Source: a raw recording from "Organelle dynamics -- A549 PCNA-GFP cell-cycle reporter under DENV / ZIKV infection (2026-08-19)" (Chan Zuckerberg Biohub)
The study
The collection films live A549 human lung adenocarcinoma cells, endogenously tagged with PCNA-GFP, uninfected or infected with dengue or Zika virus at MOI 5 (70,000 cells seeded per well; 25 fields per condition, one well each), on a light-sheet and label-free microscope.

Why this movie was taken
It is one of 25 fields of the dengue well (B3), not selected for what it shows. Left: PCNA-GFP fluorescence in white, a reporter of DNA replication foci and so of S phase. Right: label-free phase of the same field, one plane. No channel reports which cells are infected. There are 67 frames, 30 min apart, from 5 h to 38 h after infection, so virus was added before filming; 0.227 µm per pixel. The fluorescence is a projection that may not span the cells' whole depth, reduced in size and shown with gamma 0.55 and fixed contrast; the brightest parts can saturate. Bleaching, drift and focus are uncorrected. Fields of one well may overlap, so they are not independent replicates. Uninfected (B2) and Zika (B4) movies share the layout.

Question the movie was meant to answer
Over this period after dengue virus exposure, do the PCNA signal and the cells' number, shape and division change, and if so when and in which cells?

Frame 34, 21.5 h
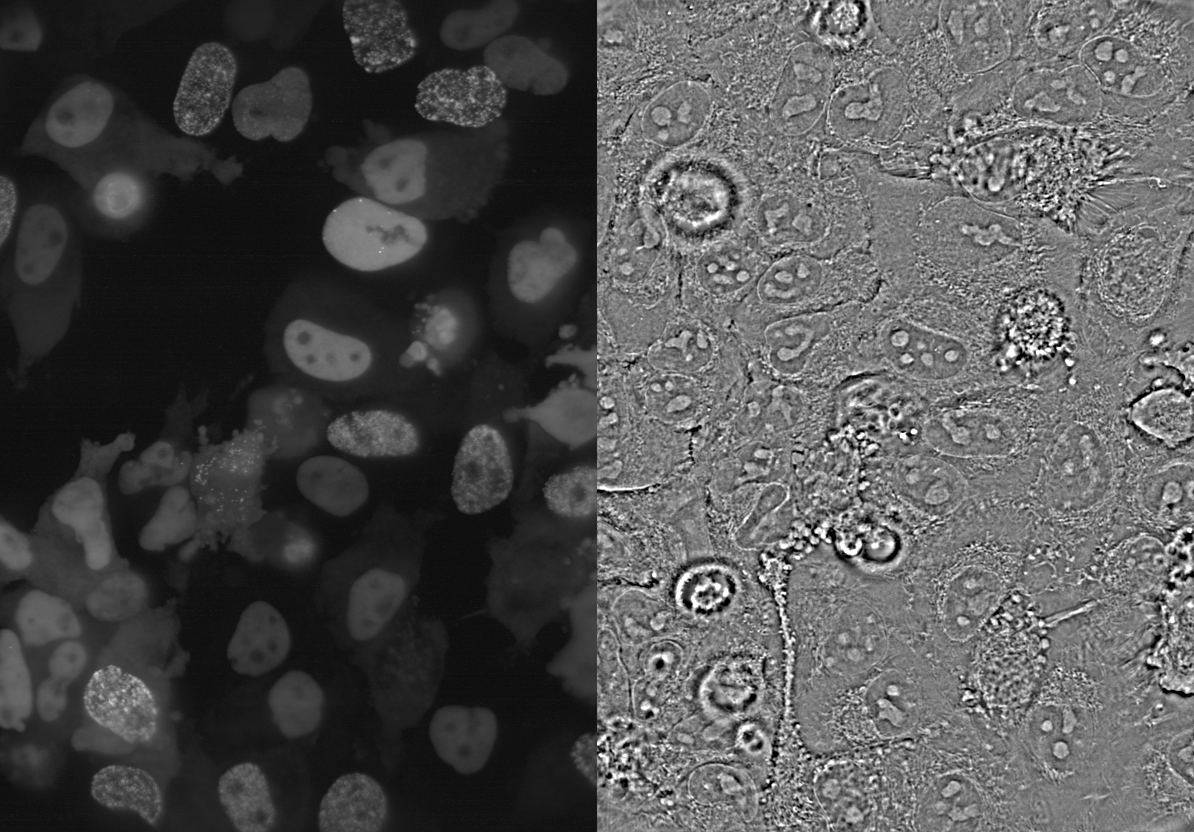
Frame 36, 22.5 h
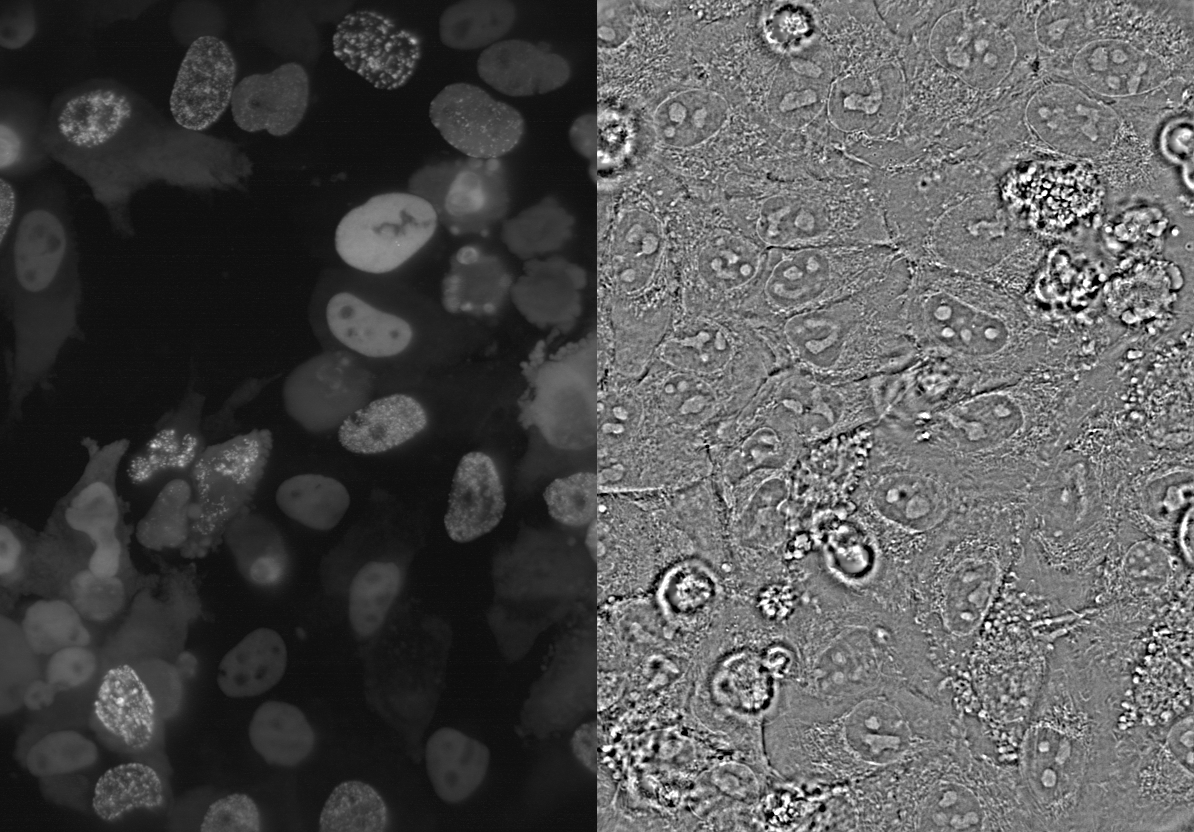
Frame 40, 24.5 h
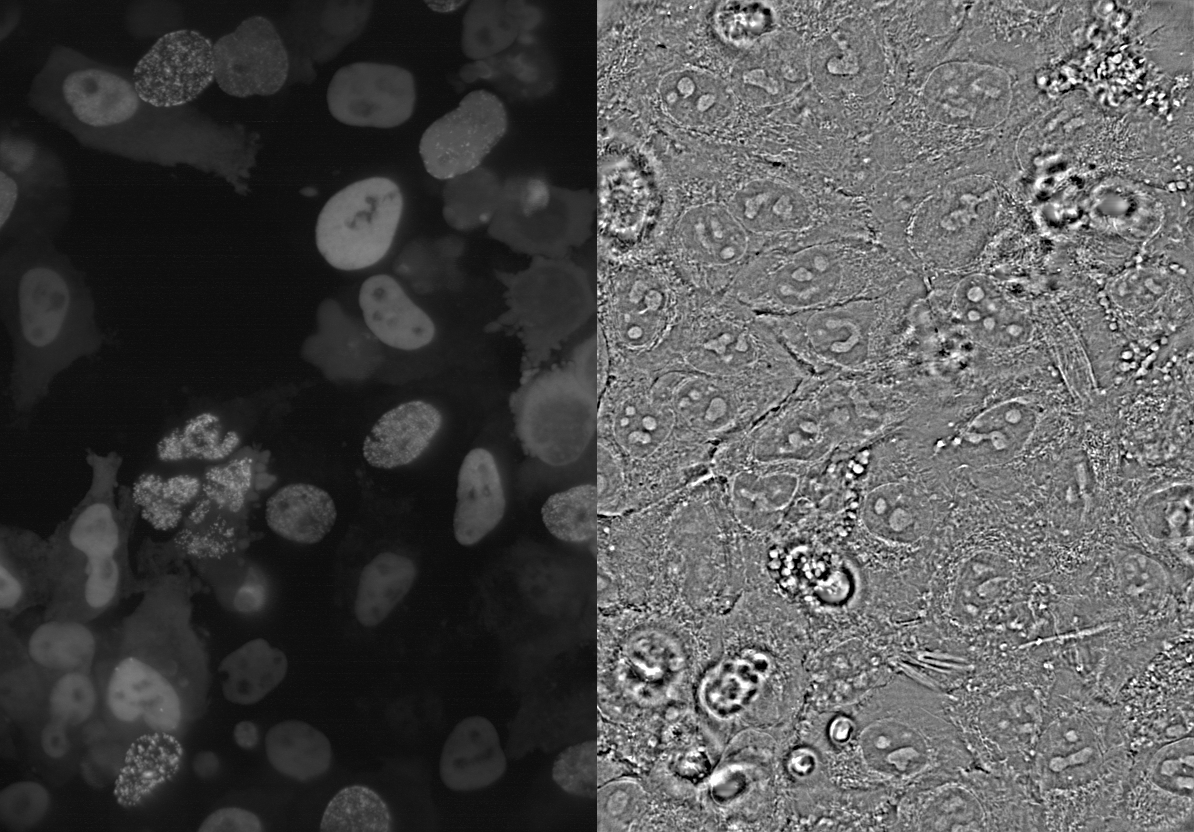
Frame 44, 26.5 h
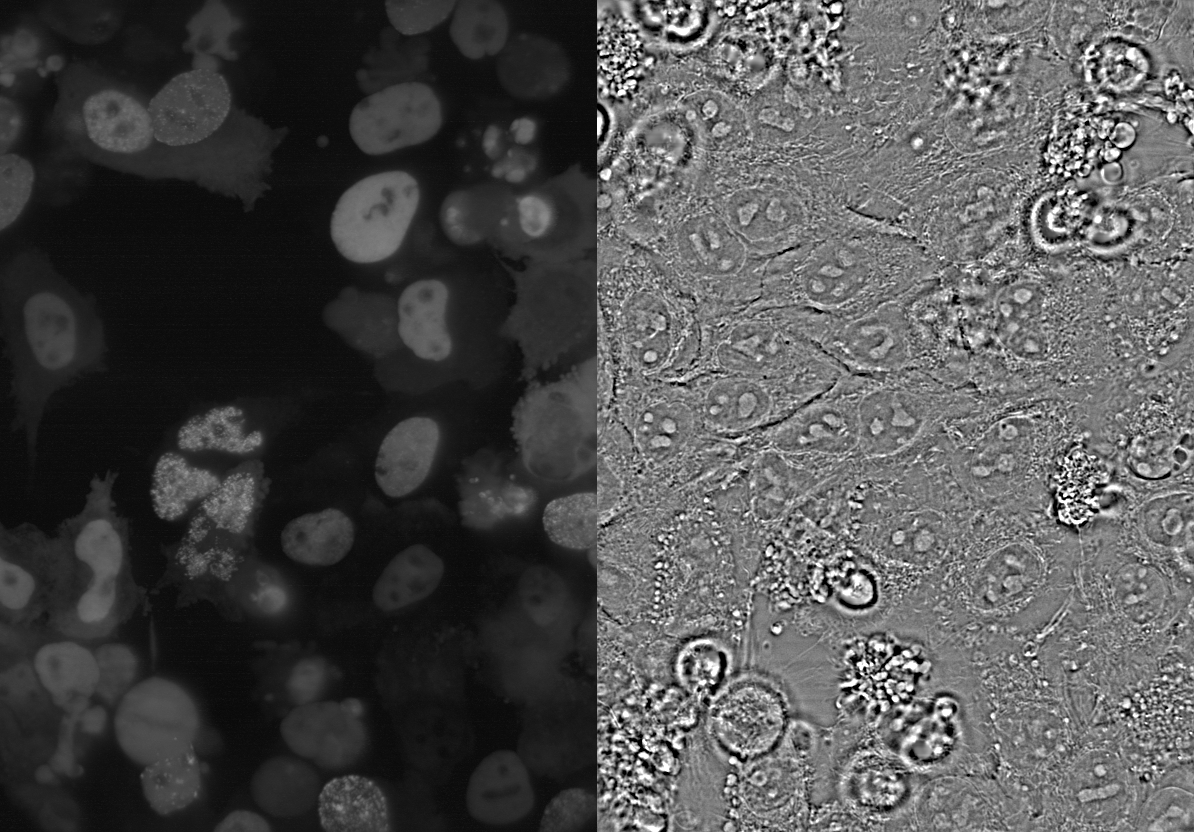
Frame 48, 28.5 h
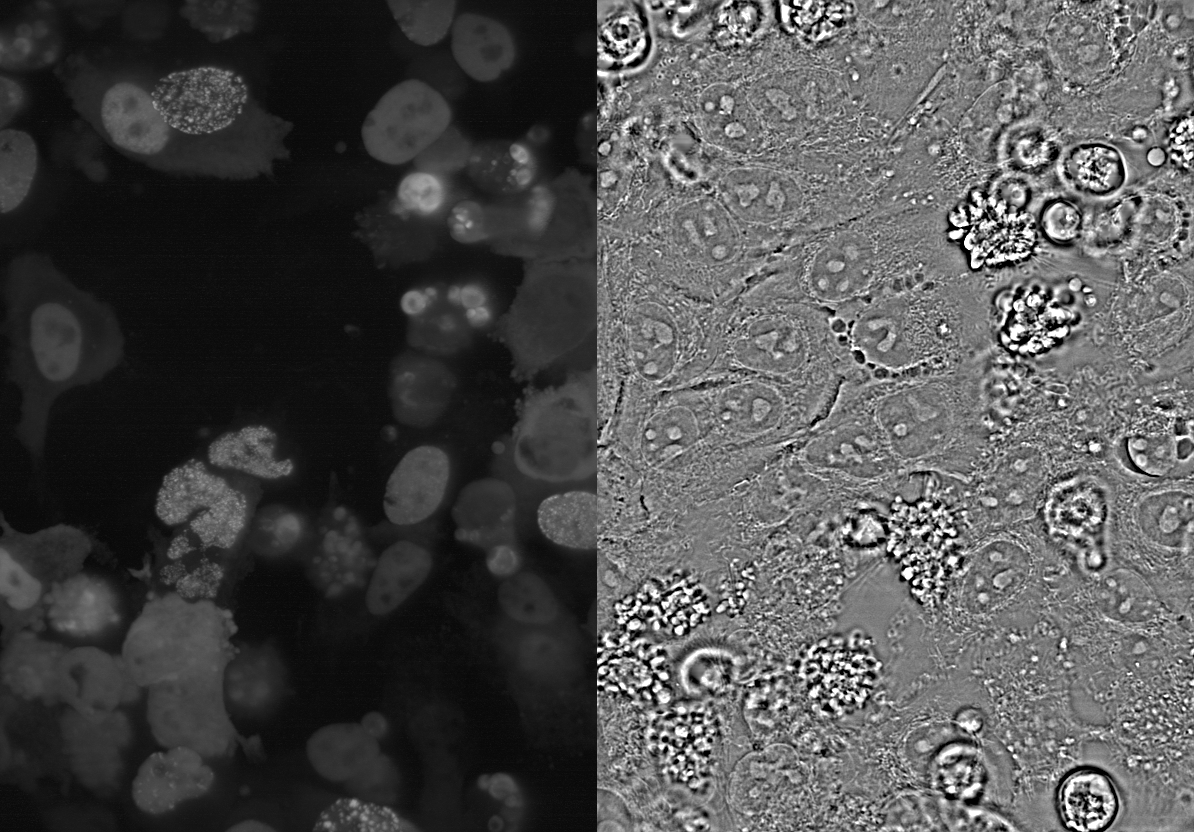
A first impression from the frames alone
PCNA may already be in the cytoplasm of an interphase cell before the mitosis whose daughters never refill. Frames: at 23.5-25.5 h this cell's nucleus holds late-S clusters and then smooth PCNA, while a broad PCNA-containing cytoplasm extends from it. That area disappears as the cell rounds by 26.5 h, so it probably belongs to this cell. Comparable late-S and G2 nuclei at 8-10.5 h sit in much darker cytoplasm. Inference: if so, loss of PCNA confinement begins in interphase, and faulty envelope rebuilding after mitosis cannot be the whole cause. A neighbour's overlapping cytoplasm or higher PCNA expression are alternatives.

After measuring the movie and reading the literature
One dengue-well cell leaks PCNA before dividing
In one cell of a dengue-exposed culture, a protein normally kept in the nucleus was already unusually abundant in the cytoplasm for about four and a half hours before division; with only one clear case, neither a viral cause nor a link to its daughters' later failure to re-concentrate the protein is shown.

What is missing comes first: no channel marks infected cells, only one clear cell was found, and counts do not separate the wells. High cytoplasmic PCNA before mitosis was clear in 1 of 6 dengue-well mothers and 0 of 3 uninfected mothers.

PCNA normally stays in the nucleus until the envelope breaks down (PMC5464964). In this cell a ruffled, PCNA-containing sheet extends from the nucleus from 21.5 to 26.0 h. At 26.5 h the cell rounds and the sheet falls from 44 units to 1.4, leaving a retraction fibre. No other nucleus occupies it, so it is very probably this cell's own cytoplasm.

The level is unusual among cells about to divide. Its cytoplasm-to-nucleus ratio in G2 is 0.24-0.28; four other mothers in the field measure 0.02-0.06 and three uninfected mothers 0.03-0.08. Expression is an unlikely explanation: a mother dividing at 11 h reached an equal mitotic concentration (111 against 98-101) at a ratio of 0.05.

Could the projection have made it? Not wholly. It cannot easily make a sharp-edged sheet that empties on rounding. But the projection may not span the depth, a control's total signal was not conserved through mitosis, and dead cells overlie the nucleus, so the ratio itself may be inflated. Gamma was undone and saturation is slight.

The interpretation exceeds the evidence. No onset is seen: cytoplasm is flat, and the ratio rises because nuclear signal falls after foci disperse. Infection is not shown as the cause: uninfected interphase nuclei reach 0.18-0.29, and some dengue-well nuclei are high already before 10 h. Per-frame high-ratio fractions rise with time in dengue (0.4 to 9.1%) and not in uninfected cells (5.3 to 0.9%), but these are repeated frames of few cells from single wells. One mother in field 0119 is intermediate at 0.15.

The link to the daughters is loose. This cell's daughters stay diffuse to about 35 h. A mother dividing at 18.5 h was tightly confined (0.02-0.03), yet its followed daughter also lacked a clear filled nucleus, though it may have been dying.

What survives is narrow: in this one cell, cytoplasmic PCNA preceded mitosis, so faulty envelope rebuilding cannot explain all of it.

The record reports no results. Nearest opened papers are dengue nucleoporin damage (PMC7354628) and SARS-CoV-2 cytoplasmic PCNA (PMC9168989). The decisive test, not possible here, is every tracked S/G2 mother in full-depth volumes with an infection marker.

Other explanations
1. Neighbour's cytoplasm: about 7%. For: crowding, overlap before 21.5 h. Against: no second nucleus, and the area empties in the one frame in which this cell rounds.

2. Higher PCNA expression: about 10%. Against: one mother of equal or higher mitotic concentration and brighter nucleus (265-291) has C/N 0.05.

3. Ordinary variation unrelated to virus: about 55%. For: one clear cell; 1 of 6 versus 0 of 3 mothers is no difference; uninfected interphase nuclei reach 0.18-0.29 at N 110-130, and Zika-well nuclei 0.28-0.29 at 6-7 h. Against: 0 of 3 uninfected mothers showed it.

4. Thick cytoplasm, incomplete-depth projection or haze from overlying dead cells: about 20% as main cause. For: the projection may not span the depth, total signal was not conserved at a control mitosis, and dead cells overlie the nucleus. Against: similar footprint, and a sharp ruffled edge in an ROI away from the debris.

5. Early envelope breakdown: below 5%. Replication foci and a sharp nuclear edge persist while cytoplasm is bright.

These overlap and need not sum to one.

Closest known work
Nearest for virus and mechanism: PMC7354628 (opened, passages). Dengue and Zika infection and NS2B3 alter nucleoporins (Nup153, Nup98, Nup62 for dengue) in Huh-7 cells. Same: virus, time window, a plausible cause of poor nuclear confinement. Different: fixed populations, no PCNA, no cell-cycle tracking.

Nearest for PCNA: PMC9168989 (opened, passages). SARS-CoV-2 infection or M protein moves PCNA to the cytoplasm. Different: virus, a specific M-PCNA interaction, no mitosis. It also notes cytoplasmic PCNA in cancer cells and neutrophils, so cytoplasmic PCNA alone is not new.

PMC5464964 (opened, passages): tagged endogenous PCNA; it enters the cytoplasm after envelope breakdown. Uninfected cells; no pre-mitotic leak in the passages read.

PMC5069676 (abstract only): cytosolic PCNA through increased nuclear export in leukaemia cells.

Left as new: one live example, in a dengue-exposed well, of high cytoplasmic PCNA before a tracked mitosis. Searches for dengue with PCNA and flavivirus cell-cycle imaging found no matching report; they were limited.

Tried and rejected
- First segmentation script returned no output; lighter version used.
- Pooled ring ratios are not a test: rings catch neighbours and tracked frames are not independent. They did give higher 90th percentiles in dengue smooth bright nuclei (0.32 early, 0.31 middle, 0.22 late) than in uninfected ones (0.13, 0.09, 0.03). The dengue value is already high at 5-14.5 h, which speaks against a late viral effect or reflects crowding.
- Readings against uniqueness, not traced to division: main frames 35-37 near (460,190), N 201-208, 0.23-0.27; field 0119 frames 6-11 near (50,215), N 147-200, 0.32-0.38 (identity not checked); field 0008 frame 63, N 138, 0.24; Zika frame 34, N 155, 0.24.
- Per-frame fractions with C/N of 0.2 or more: dengue 0.4%, 4.5%, 9.1% (early, middle, late); uninfected 5.3%, 1.2%, 0.9%; Zika 4.5%, 12.2%, 9.5%. Repeated frames of few cells in single wells; the rise is suggestive only.
- Test cell before frame 34 rejected for neighbour overlap.
- Tracking of an uninfected frame-43 mother failed and was discarded.
- Total signal was not conserved in a control mitosis (1,843 to 718 thousand units; neighbours may be included), so integrated cytoplasmic fractions are not claimed.
- The bright nucleus at (373,224) was not seen to divide cleanly; used only as an interphase comparison.
- The 18.5 h daughter was mis-framed; that claim rests on strips 23 and 28.

